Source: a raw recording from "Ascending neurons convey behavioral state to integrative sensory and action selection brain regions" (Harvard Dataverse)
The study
A screen of ascending neurons, which project from the fly's ventral nerve cord to the brain. Axons were imaged by two-photon microscopy in tethered adult female Drosophila on a spherical treadmill, behaving spontaneously or after CO2 puffs.

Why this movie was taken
It is one of 50 lines, each with a representative video; different lines label different neurons and are not controls for each other. SS38592 split-Gal4 drives OpGCaMP6f (cyan, calcium) and tdTomato (red, activity-independent); whitish where both are bright. Top: side camera, fly facing right, scale unknown. Bottom: simultaneous cross-section of axons in the neck connective, about 0.17 µm/pixel horizontally, vertical scale unknown. White outlines and magenta numbers are burned-in ROI marks that can hide axons. 300 frames at 30 frames/s, 0 to 9.97 s; the two-photon image updates only about 4.3 times/s. No puff occurs in the excerpt; one ended about 3.3 s before it. The window was picked automatically from fluorescence traces. The video is compressed, cropped and shrunk, not dF/F; speckle is noise, black or warped margins are probably padding or motion correction, and no visible change does not mean no activity. The fastest leg steps are barely resolved.

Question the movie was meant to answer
Does fluorescence in these axons change over time, and if so, is it related to what the fly is doing?

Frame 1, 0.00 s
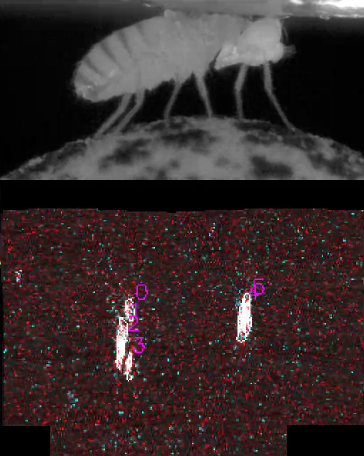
Ascending neurons carry information from the fly's leg- and wing-controlling ventral nerve cord up to the brain, probably telling it what the body is doing, such as walking, resting or grooming. Their axons must pass through the narrow neck connective, and here SS38592 labels a few of them, seen in cross-section as two compact groups on either side of the connective. When such an axon fires, calcium enters through voltage-gated channels and OpGCaMP6f brightens within a fraction of a second, then fades more slowly as calcium is cleared. TdTomato does not respond to calcium, so a shift of OpGCaMP6f relative to it points to activity, whereas both changing together suggests that the tissue moved. The experiment asks whether such shifts follow the fly's spontaneous behaviour.

At this moment the fly is upright with its visible legs extended down to the ball, a posture that fits standing or a stance phase of walking; one frame cannot separate them. Both axon groups look bright in the two reporters, but the tightly packed ROI outlines cover much of them, so resting calcium cannot be judged. The last CO2 puff ended about 3.3 s ago, so a lingering response to it remains possible.

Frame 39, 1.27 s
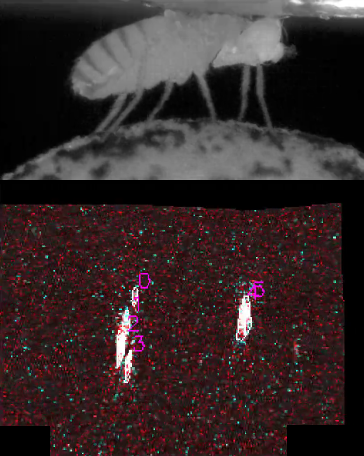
The fly is walking, mostly forward but not steadily. Forelegs repeatedly swing out ahead of the head and return to the ball, and other legs lift and re-plant. Patches on the ball travel from under the head toward the abdomen until about 0.35 s and again from about 0.75 s. In between, the legs keep stepping but forward progress stalls, and the ball briefly rolls toward the head and sideways, so the fly probably turns or sidesteps. Local circuits in the ventral nerve cord probably generate the stepping rhythm, using feedback from leg sense organs, and ascending axons could report it to the brain.

Both axon groups stay bright throughout. The dim edges of the upper left axons, which are not saturated, lean toward tdTomato, and OpGCaMP6f shows no clear rise against it during the walking. The outlines and the saturated cores hide much of the signal. A lateral process outside the ROIs comes into view at about 0.57 s and is gone by about 1.03 s. It carries the two reporters in nearly equal amounts and leaves in both while the neck tissue shifts, so it more likely drifted through the imaging plane than fired.

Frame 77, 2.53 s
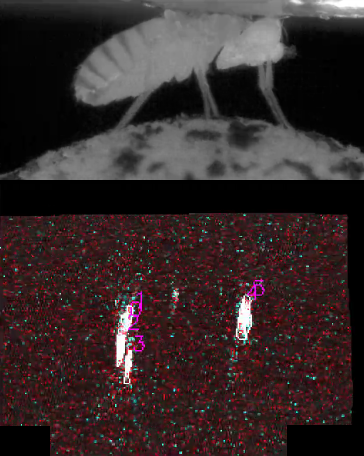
The fly comes to a halt in two steps. It first pauses from about 1.3 to 1.5 s with all visible legs planted and the ball still. It then steps again: the ball rolls toward the head and away from the near side until about 1.7 s, which fits a turn, and forward walking resumes until about 2.2 s. As the last steps end, the ball rolls back toward the head from 2.2 to 2.4 s, is still for a moment, and starts to shift again by 2.53 s, with the forelegs planted ahead and the abdomen a little lower. The reversal could be the body settling as the legs brace. In other work, flies halt either by inhibition of walking commands in the brain or by an active brake in the nerve cord, which includes ascending neurons [PMC11446846]; this movie cannot say which acts here.

Both axon groups remain bright, but the upper left axons begin to change. Their dim edges, tdTomato-rich during walking, shift toward OpGCaMP6f in the updates at about 2.2 and 2.4 s, as the fly halts. The brief pause at 1.3 to 1.5 s produced no such shift. This fits a calcium rise at the stop, but it rests on one or two updates and the tissue is also moving. Faint spots between the groups come and go, mostly in both reporters, which fits neck tissue shifting better than firing.

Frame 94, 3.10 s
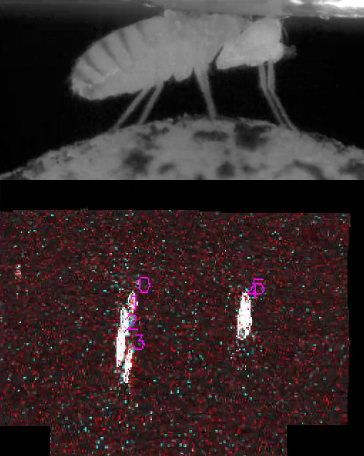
The fly settles from its halt into standing. One last adjustment runs from about 2.5 to 2.65 s: both hind legs become visible on the ball, the middle and forelegs change position slightly, and the ball rolls a little further toward the head before easing back slightly. After that the legs stay planted and the ball is nearly still. The abdomen tip, lowered at the halt, rises again within about 0.2 s as the body settles. Leg muscles are now probably holding posture with steady tone, loading leg sense organs that could still inform ascending neurons.

Both axon groups stay bright into standing. In the upper left axons the dim edges keep more OpGCaMP6f relative to tdTomato than during walking, though less than at the first update after the halt. A signal that reported stepping alone should be falling by now, so this direction fits activity linked to stopping or standing, with displacement of the tissue as the alternative. The lowest left axon looks patchier by the end, but with redrawn outlines and shifting tissue this cannot be read as calcium decay. The spot between the groups fades and a faint one appears lateral to the left group while the tissue margin shifts, again favouring movement through the imaging plane.

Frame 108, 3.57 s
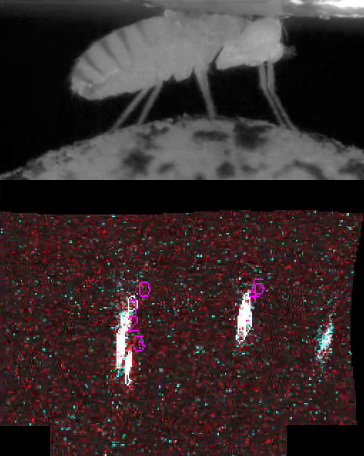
The fly keeps standing, its legs planted and the ball still, so leg motor neurons are probably sustaining a steady postural tone. Both outlined axon groups stay bright about a second after walking ended, and the upper left axons keep a higher OpGCaMP6f-to-tdTomato balance than during walking.

The new event is outside the ROIs: the elongated process lateral to the right group, last seen while the fly walked, is back from about 3.12 s and persists into the next update. Its tdTomato is about as bright as on that earlier visit, but its OpGCaMP6f is now about 40% brighter and dominates it. Its appearance is explained by movement, because firing alone could not make tdTomato appear; the faint spot lateral to the left group vanishes as it arrives, a spot between the groups flickers in and out, and the tissue margin shifts. Its changed reporter balance is not explained by movement alone, and suggests that the process carries more calcium in standing than it did in walking. A different depth of cut, or only two walking updates to compare with, could still mislead. No visible movement of the legs accompanies it.

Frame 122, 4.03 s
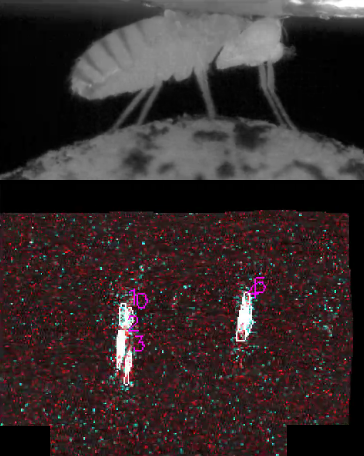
The fly keeps standing, its legs planted and the ball still, while its neck tissue apparently continues to shift. The process lateral to the right group stays bright through 3.80 s, then nearly vanishes by 3.87 s, within a single two-photon update. Its tdTomato core disappears along with its OpGCaMP6f, leaving only faint flecks. Falling calcium cannot extinguish tdTomato, and OpGCaMP6f normally fades more gradually, so the process most likely left the imaging plane. This strengthens the earlier motion reading, although the process could also have been active while in view. The spot between the groups fades at the same update, which fits a shared displacement. With the legs still, small neck-muscle or gut movements are possible drivers, but none is visible.

The outlined axons remain bright about 1.4 s after the last adjustment of the legs. The upper left axons and the lower tip of the right group look patchier, but the outlines shift in that same update, so this is not convincing evidence of falling calcium after walking.

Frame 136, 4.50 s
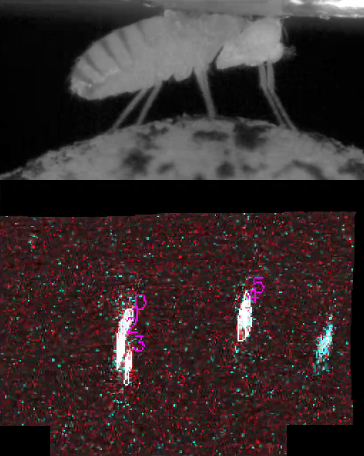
The fly keeps standing with its legs planted and the ball still, while the process lateral to the right group returns. It had nearly vanished for a single two-photon update, is back by 4.10 s at full length, and stays through the next update to 4.50 s. Leaving and returning this fast, in both reporters and with the tissue margin shifting each time, fits a process near the edge of the imaging plane moving out and back. A calcium fall and rise would have left its tdTomato in place.

Its reporter balance has changed, however. Its tdTomato is no brighter than when it crossed the plane during walking, but its OpGCaMP6f is now about twice as bright, and brighter than at 3.1 to 3.6 s. Expression cannot change this fast, and movement should alter both reporters, so calcium in this process has probably risen since the fly stopped.

The outlined axons stay bright. The upper left axons fill in again by 4.33 s, so their earlier patchiness was probably displacement rather than calcium decay after walking. At the right group's lower tip, tdTomato shows through, but this was already so at 4.03 s and follows no behaviour.

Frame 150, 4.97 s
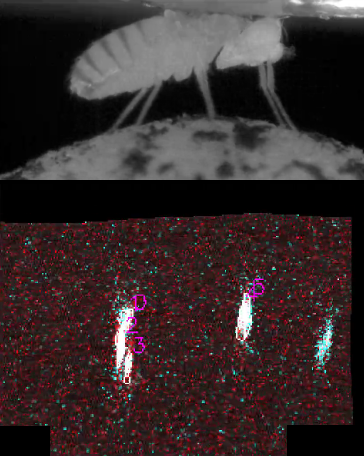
The fly goes on standing, legs planted and ball almost still, now about 2.3 s after its last leg adjustment, so the leg motor system is probably still holding steady postural tone. The process lateral to the right group has stayed in view since 4.10 s. It shortens somewhat from 4.57 to 4.73 s, losing both reporters together, then regains its length by 4.80 s with OpGCaMP6f still dominating. Its OpGCaMP6f remains about twice its walking level for similar tdTomato, so sustained calcium during standing now explains it better than a brief burst or uneven expression.

While it is shorter, small spots appear just above the left group and between the groups, and they vanish as it lengthens. Such opposite changes, with the tissue margin shifting, fit small neck movements trading processes through the imaging plane.

The outlined axons stay bright. The right group's lower tip fills in as the lowest left axon's tip shows more tdTomato, more likely displacement or outline shifts than firing. The upper left axons still hold more OpGCaMP6f relative to tdTomato than during walking.

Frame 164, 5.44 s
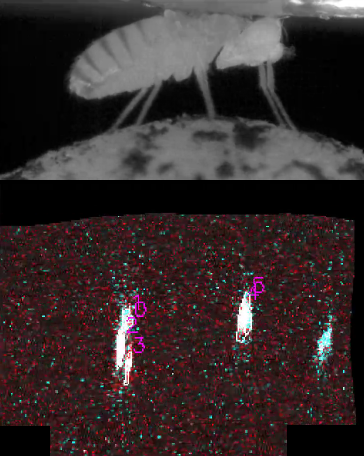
The fly keeps standing, now about 2.8 s after its last leg adjustment, with its legs planted and the ball almost still, so its leg muscles probably still carry steady postural load. The process lateral to the right group remains through both two-photon updates, making over 1.3 s in view since 4.10 s. It becomes slightly more compact, but OpGCaMP6f still dominates around a core where both reporters overlap. Its OpGCaMP6f is still about twice its walking level with tdTomato little changed, which fits calcium held up through the stand better than a brief burst.

In the update at 5.27 s, OpGCaMP6f stands out more at the top of the left group, the clearest step so far in a rise that began around the halt. A gradual calcium rise in these upper left axons is therefore plausible. The lowest left axon looks thinner and the right group's lower tip empties inside its outline in the same update, as the outlines and tissue margin shift, so displacement could account for part of it.

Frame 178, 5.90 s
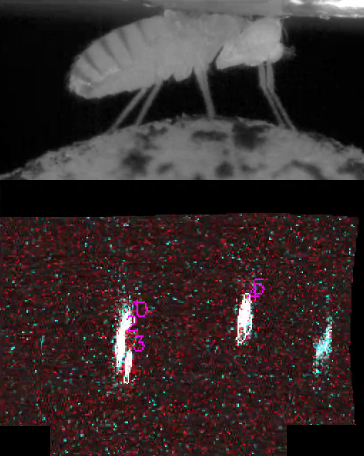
The fly keeps standing, legs planted, now about 3.3 s after its last leg adjustment, while its neck tissue probably makes another brief excursion. The process lateral to the right group all but vanishes for one two-photon update, from 5.50 to 5.67 s, leaving sparse OpGCaMP6f flecks, and is back by 5.74 s at nearly its former size. Its tdTomato core goes and returns with it and the tissue margin shifts both times, repeating the disappearance near 3.9 s. A fall in calcium would have spared tdTomato, so the process most likely slipped out of the imaging plane again. On return its OpGCaMP6f is still about twice its walking level, so the raised calcium probably outlasts the excursion.

The body is not perfectly still: the ball and head shift back by a fraction of a per cent of body length between about 5.5 and 5.7 s, and the abdomen tip has crept back by about 1% since 4 s. A faint OpGCaMP6f-rich spot appears lateral to the left group as the process returns, so the two sides do not always trade places.

The outlined axons stay bright. The lowest left axon fills in again, which favours displacement for its earlier thinning, and tdTomato shows through the right group's lower tip without any behavioural change.

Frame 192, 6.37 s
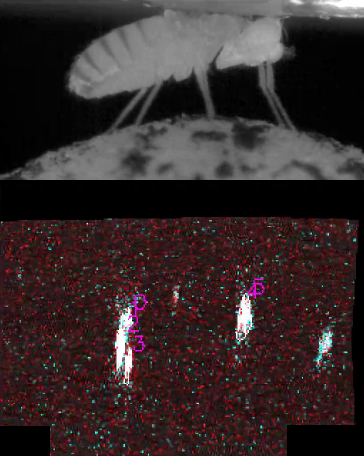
The fly keeps standing, its legs planted and the ball almost still, about 3.7 s after its last leg adjustment. In other preparations, GCaMP6f-type signals mostly decay within a second or two of firing, so a calcium rise driven only by walking should have largely faded by now. Instead the upper left axons and the process lateral to the right group both hold more OpGCaMP6f for their tdTomato than they did while the fly walked. Activity that starts with the halt and continues through standing would explain this. The saturated cores of the other outlined axons could hide either a rise or a fall.

The process lateral to the right group remains in view, OpGCaMP6f-rich around a core where both reporters overlap. It looks elongated from 5.97 s, then shorter and more compact by 6.20 s. In that same update a small spot with both reporters reappears between the groups, the lowest left axon looks fuller and the tissue margin shifts. These changes on both sides, without leg movement, again fit a small neck displacement better than coordinated firing.

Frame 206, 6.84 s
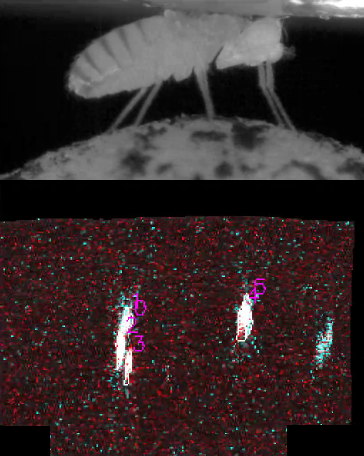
The fly keeps standing, legs planted, about 4.2 s after its last leg adjustment, so its leg muscles probably still hold the same postural load. The ball creeps very slightly toward the abdomen, by about 0.2% of body length, too little to be a step. The process lateral to the right group lengthens over two two-photon updates, by 6.44 s and again by 6.67 s, and becomes more diffuse. Its core, where both reporters overlapped at 6.37 s, is less concentrated by the second update, but its total OpGCaMP6f and tdTomato hardly change. A fresh calcium rise should brighten OpGCaMP6f alone, so the imaging plane is more likely cutting the same process at a different depth or angle as the neck tissue shifts. Its balance stays well above that seen during walking, so this displacement does not undo the earlier evidence for raised calcium.

The spot between the groups vanishes at the first update, as the tissue margin moves. The lowest left axon and right lower tip empty partly inside their outlines, with tdTomato showing in the latter. The remaining outlined axons stay bright, with no further change during this part of the stand.

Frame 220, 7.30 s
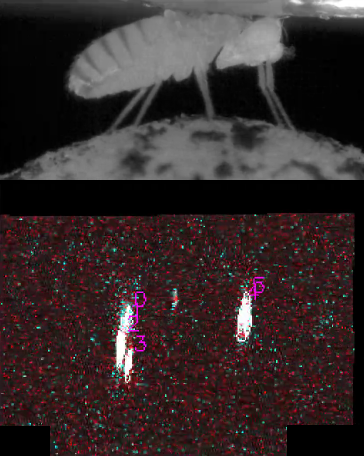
The fly keeps standing, legs planted and ball almost still, about 4.7 s after its last leg adjustment, while its neck tissue probably makes another excursion. The process lateral to the right group regains a dense core carrying both reporters, still OpGCaMP6f-rich around it, by 6.90 s, then almost vanishes between 7.00 and 7.14 s, leaving sparse flecks through 7.30 s. A spot carrying both reporters appears between the groups in the same update, as the tissue margin shifts. A calcium fall would not produce that spot, so displacement again fits better.

This is the third near-disappearance, after those near 3.9 and 5.5 s, at roughly 1.6 s spacing. A recurring internal movement, perhaps of the gut, is possible, but three events are few and slow sampling could disguise a faster rhythm. The spot faded during the first disappearance, so the displacements are not identical.

The lowest left axon fills in while the upper left axons look patchier but OpGCaMP6f-rich at their edges, as through most of the stand. Losing the lateral process from the plane does not lower this balance, so the two are at least partly independent.

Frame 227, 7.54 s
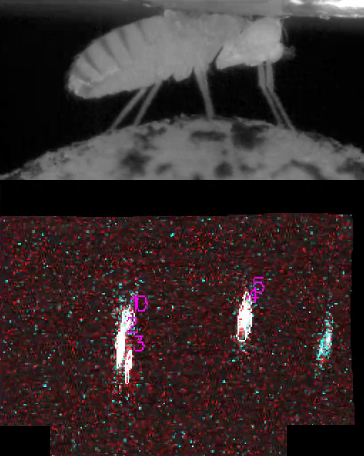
The fly keeps standing, legs planted and ball almost still, about 4.9 s after its last leg adjustment, while its neck tissue probably moves back from the third excursion. The process lateral to the right group returns at nearly full length by 7.34 s, within one two-photon update, as the spot between the groups vanishes and the tissue margin shifts. OpGCaMP6f dominates its edges, and its core carries both reporters, as it did just before it left. Firing cannot restore tdTomato, so the process has re-entered the imaging plane, with OpGCaMP6f still above its walking level. All three absences lasted about one update, so the displacements are brief and their true duration is poorly resolved.

The right group's lower tip partly empties to show tdTomato, and the lowest left axon looks thinner inside its outline, as in some earlier visits of the process. Displacement explains this more simply than a calcium fall without any change in behaviour. The other outlined axons stay bright.

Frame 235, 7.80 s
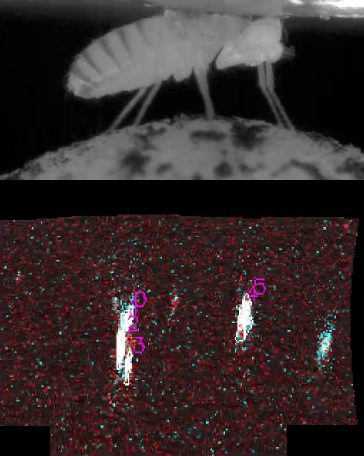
The fly keeps standing, legs planted and ball still, about 5.2 s after its last leg adjustment, while its neck tissue probably makes a smaller shift. The process lateral to the right group lengthens by 7.57 s, then is more compact at 7.80 s with OpGCaMP6f still dominating its edges. In that later update a faint, tdTomato-rich spot returns between the groups, which calcium entry could not produce, and the tissue margin warps.

Similar shortening with a spot occurred near 4.6 and 6.2 s, each about 0.7 s after a near-disappearance, as now. This repeated sequence, roughly every 1.6 s, strengthens the case for a recurring internal movement, perhaps of the gut or neck muscles, although sampling may still disguise its true rate.

The top of the left group becomes patchier and tdTomato shows beside its lower axons at 7.80 s. Displacement is the likelier cause; the outlined axons otherwise stay bright, with no calcium change tied to behaviour.

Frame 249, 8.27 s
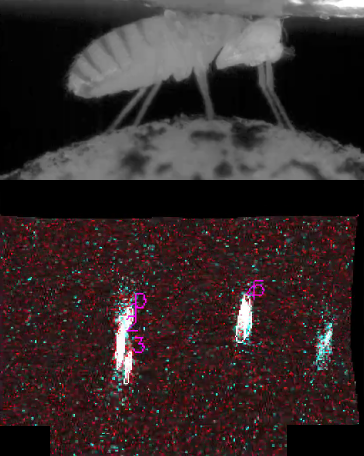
The fly keeps standing, legs planted and ball still, about 5.6 s after its last leg adjustment, while its neck tissue probably continues the repeating shift. By 8.04 s the tdTomato-rich spot between the groups is gone and the tissue margin tilts. By 8.27 s the margin levels and the process lateral to the right group becomes longer and more diffuse, with both reporters still overlapping in its core and OpGCaMP6f dominating its edges. Because tdTomato persists, there is no sign of a separate calcium rise.

Spots between the groups also vanished near 4.8 and 6.4 s, each about 0.9 s after a near-disappearance, as now. This fits a recurring internal movement, which would predict another near-disappearance around 8.7 s, though the slow sampling makes that tentative.

The right group's lower tip empties inside its outline at 8.04 s and partly refills by 8.27 s, probably through displacement. The outlined axons otherwise stay bright, with no calcium change tied to behaviour.

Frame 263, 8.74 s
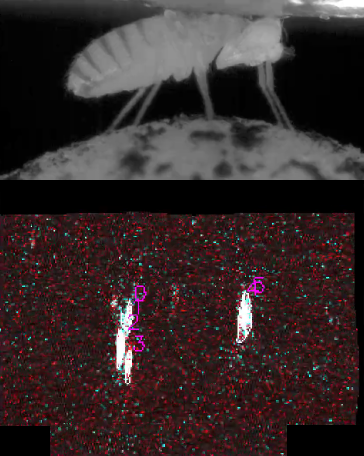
The fly keeps standing, legs planted and ball almost still, about 6.1 s after its last leg adjustment, while its neck tissue probably makes the predicted fourth excursion. The process lateral to the right group is slightly more compact with a weaker core at 8.50 s, then nearly vanishes between 8.67 and 8.74 s in both reporters, as the tissue margin shifts. Faint spots carrying both reporters appear between the groups and beside the top of the left group, which falling calcium could not produce.

Four disappearances spaced about 1.6 s apart make a rhythmic internal movement considerably more likely. Slow gut contractions are possible. The heart is another candidate: fly hearts beat about 4 to 6 times per second in other studies [PMC6447591], and sampling at 4.3 updates/s would make a beat near 3.7 or 4.9 Hz look this slow.

The upper left axons look patchier, as in the third excursion, but keep the OpGCaMP6f-rich edges they have shown since the halt. The other outlined axons stay bright, with no further change during this part of the stand.

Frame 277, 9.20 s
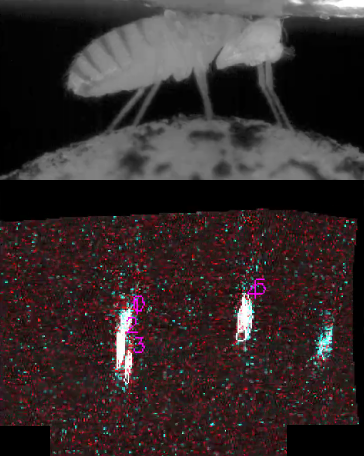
The fly keeps standing, legs planted, about 6.6 s after its last leg adjustment, while its neck tissue probably returns from the fourth excursion. The process lateral to the right group reappears at full length by 8.97 s, as the faint spots between the groups and beside the left group vanish and the tissue margin tilts. This absence again lasted about one two-photon update. By 9.20 s the process is somewhat more compact, with both reporters in its core and OpGCaMP6f dominating its edges, while the margin bows. Because tdTomato returned too, re-entry into the imaging plane explains this better than firing alone.

Just after the return, between about 9.0 and 9.1 s, the ball slips toward the abdomen by about 0.3% of body length, carrying the planted feet with it. This small push fits a slight change in leg tone, but it comes too late to have caused the excursion.

If the roughly 1.6 s sequence holds, the process should shorten further and a spot should appear between the groups near 9.4 s. A slow movement and an undersampled heartbeat both remain possible. The upper left axons fill in again, while the right group's lower tip empties inside its outline; both fit displacement.

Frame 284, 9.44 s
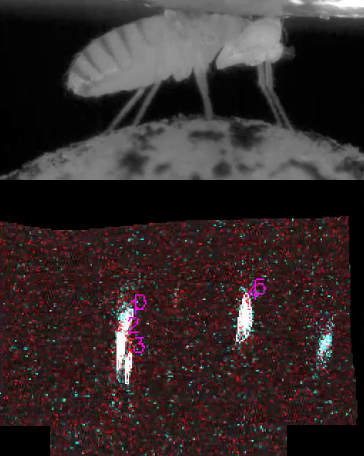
The fly keeps standing, legs planted and ball still, about 6.8 s after its last leg adjustment, while its neck tissue probably makes the predicted smaller shift. In a single two-photon update between 9.34 and 9.44 s, the process lateral to the right group shortens and a faint spot appears between the groups, carrying tdTomato with some OpGCaMP6f, as the tissue margin changes shape. Calcium entry could not add tdTomato, and the process keeps both reporters in its core, so displacement again explains the change.

This combination has now followed a near-disappearance by about 0.7 s four times, and this time it was predicted. That strengthens the case for a rhythmic internal movement, but not the choice between slow gut contractions and an undersampled heartbeat.

The upper left axons become patchier, with tdTomato showing beside the lower ones as at 7.80 s, while the lowest left axon and right lower tip fill in. The outlined axons otherwise stay bright, with no calcium change tied to behaviour.

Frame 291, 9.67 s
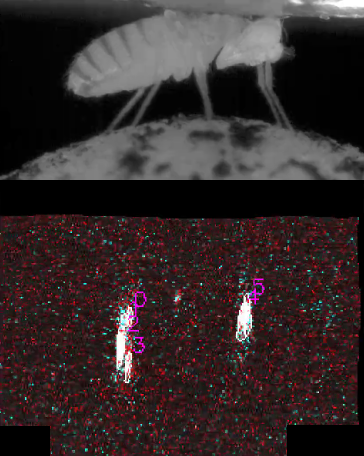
The fly keeps standing, legs planted and ball still, about 7.0 s after its last leg adjustment, but its neck tissue probably makes a fifth excursion earlier than expected. The process lateral to the right group is steady through 9.60 s, then nearly vanishes in both reporters by 9.67 s, as the tissue margin straightens. The spot between the groups becomes more distinct, carrying both reporters, which falling calcium could not produce.

This comes about 1 s after the previous disappearance, so the regular 1.6 s rhythm I inferred earlier does not hold. The process should have lengthened and the spot vanished at this update. Irregular gut or neck movements could explain this, as could a faster rhythm, such as a heartbeat, that slow sampling catches at varying phases.

Faint OpGCaMP6f flecks appear below the right group and its lower tip looks hollow, probably through displacement. The outlined axons otherwise stay bright, with no calcium change tied to behaviour.

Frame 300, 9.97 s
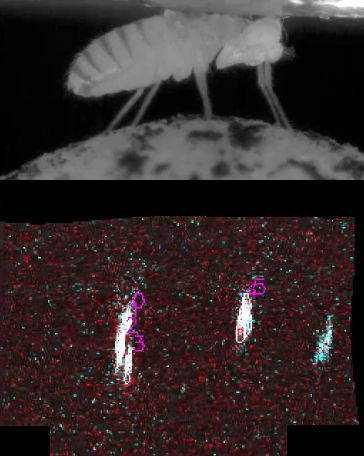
The fly remains standing at the end of the excerpt, about 7.3 s after its last leg adjustment, while its neck tissue probably returns from the fifth excursion. From about 9.65 to 9.8 s the ball and the planted feet slip toward the abdomen by about 0.5% of body length, most visibly at the forelegs, a small change of leg tone rather than a step. By 9.94 s, the process lateral to the right group is back at nearly full length, with OpGCaMP6f dominating around a core carrying both reporters. The spot between the groups vanishes and the tissue margin tilts in the same update. Returning tdTomato again favours re-entry into the imaging plane, after an absence of about one update.

The smaller shift at 9.44 s and the disappearance at 9.67 s may have been one excursion sampled twice, so the true rhythm could be faster than 1.6 s; a heartbeat remains only a candidate.

In the lateral process, OpGCaMP6f is still nearly twice as bright as during walking for about the same tdTomato, which fits calcium that rose around the halt and stayed up. The upper left axons, which also gained OpGCaMP6f after the halt, fall back toward tdTomato in this last update, too briefly to call a decline. The cores of the other outlined axons are saturated, so changes there cannot be judged.

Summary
Ascending neurons carry information about body state from the ventral nerve cord through the neck to the brain. Calcium entering an active SS38592 axon brightens OpGCaMP6f, whereas tdTomato shows where labelled tissue lies. The fly walked, with a turn or sidestep, until about 1.3 s, paused for about 0.2 s, walked again until about 2.2 s, made a last leg adjustment by about 2.65 s, then stood to 9.97 s. Rhythmic leg drive probably gave way to sustained postural muscle activity. Around the halt the upper left axons began to show more OpGCaMP6f relative to tdTomato, and they mostly kept it. A process lateral to the right group, seen briefly during walking (about 0.57 to 1.0 s), was back from 3.12 s with the same tdTomato but more OpGCaMP6f, about twice as much from 4.05 s on. It nearly vanished around 3.9, 5.5, 7.1, 8.7 and 9.7 s, each time for about one two-photon update. Because tdTomato left and returned too, the neck tissue probably carried it through the imaging plane.

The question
Yes, probably, for part of the labelled tissue, and in the direction of standing rather than walking. In the lateral process the OpGCaMP6f-to-tdTomato balance was about 1.3 during walking (0.57 to 1.0 s), about 1.9 at 3.1 to 3.6 s and about 2.3 afterwards, while its tdTomato stayed within a few per cent. Displacement explains its comings and goings, but should not change one reporter alone. In the upper left axons the unsaturated edges went from tdTomato-rich during walking to about balanced in standing, starting at about 2.2 to 2.4 s; the adjacent middle of the left group and the empty field showed no such shift. The pause at 1.3 to 1.5 s brought no shift.

This is one halt in one fly, on a compressed display. Only two walking updates show the lateral process, a depth shift could contribute, and saturated cores hide the other outlined axons. Repeated bouts with ROI traces of OpGCaMP6f relative to tdTomato are needed.

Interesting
1. OpGCaMP6f rises and stays up when the fly stops (lateral process and upper left axons). The axons may report standing, leg load or a halt command. In other work, one class of ascending neurons drives halting by stiffening the legs [PMC11446846], but whether SS38592 labels anything similar is unknown. Confidence in the rise: fairly good; in its meaning: low. Many walk-stop bouts, leg-load changes while standing and silencing during halts would separate these.

2. Neck tissue shifts repeatedly while the fly stands. Heartbeat, gut or neck-muscle movement could drive it. The absences come 7, 7, 7 and 4 updates apart, with a smaller shift three updates after each of the first four, so the apparent period could be about 0.8 s, or the alias of a faster beat. Confidence in displacement is high; in its rhythm or source, low. Faster tdTomato imaging with heart and gut recording would test this.

3. From about 4 s to the end the ball creeps toward the abdomen by about 2% of body length, in small slips (clearest at 9.0 to 9.1 and 9.65 to 9.8 s), carrying the planted feet with it, while the abdomen tip moves back about 2% and up about 1% and the thorax stays fixed. This fits slow leg extension and abdominal straightening rather than stepping. Most tissue excursions do not coincide with the slips. Confidence in the creep: high; cause: low. Pose tracking over longer stands, compared with axon traces, would test it.

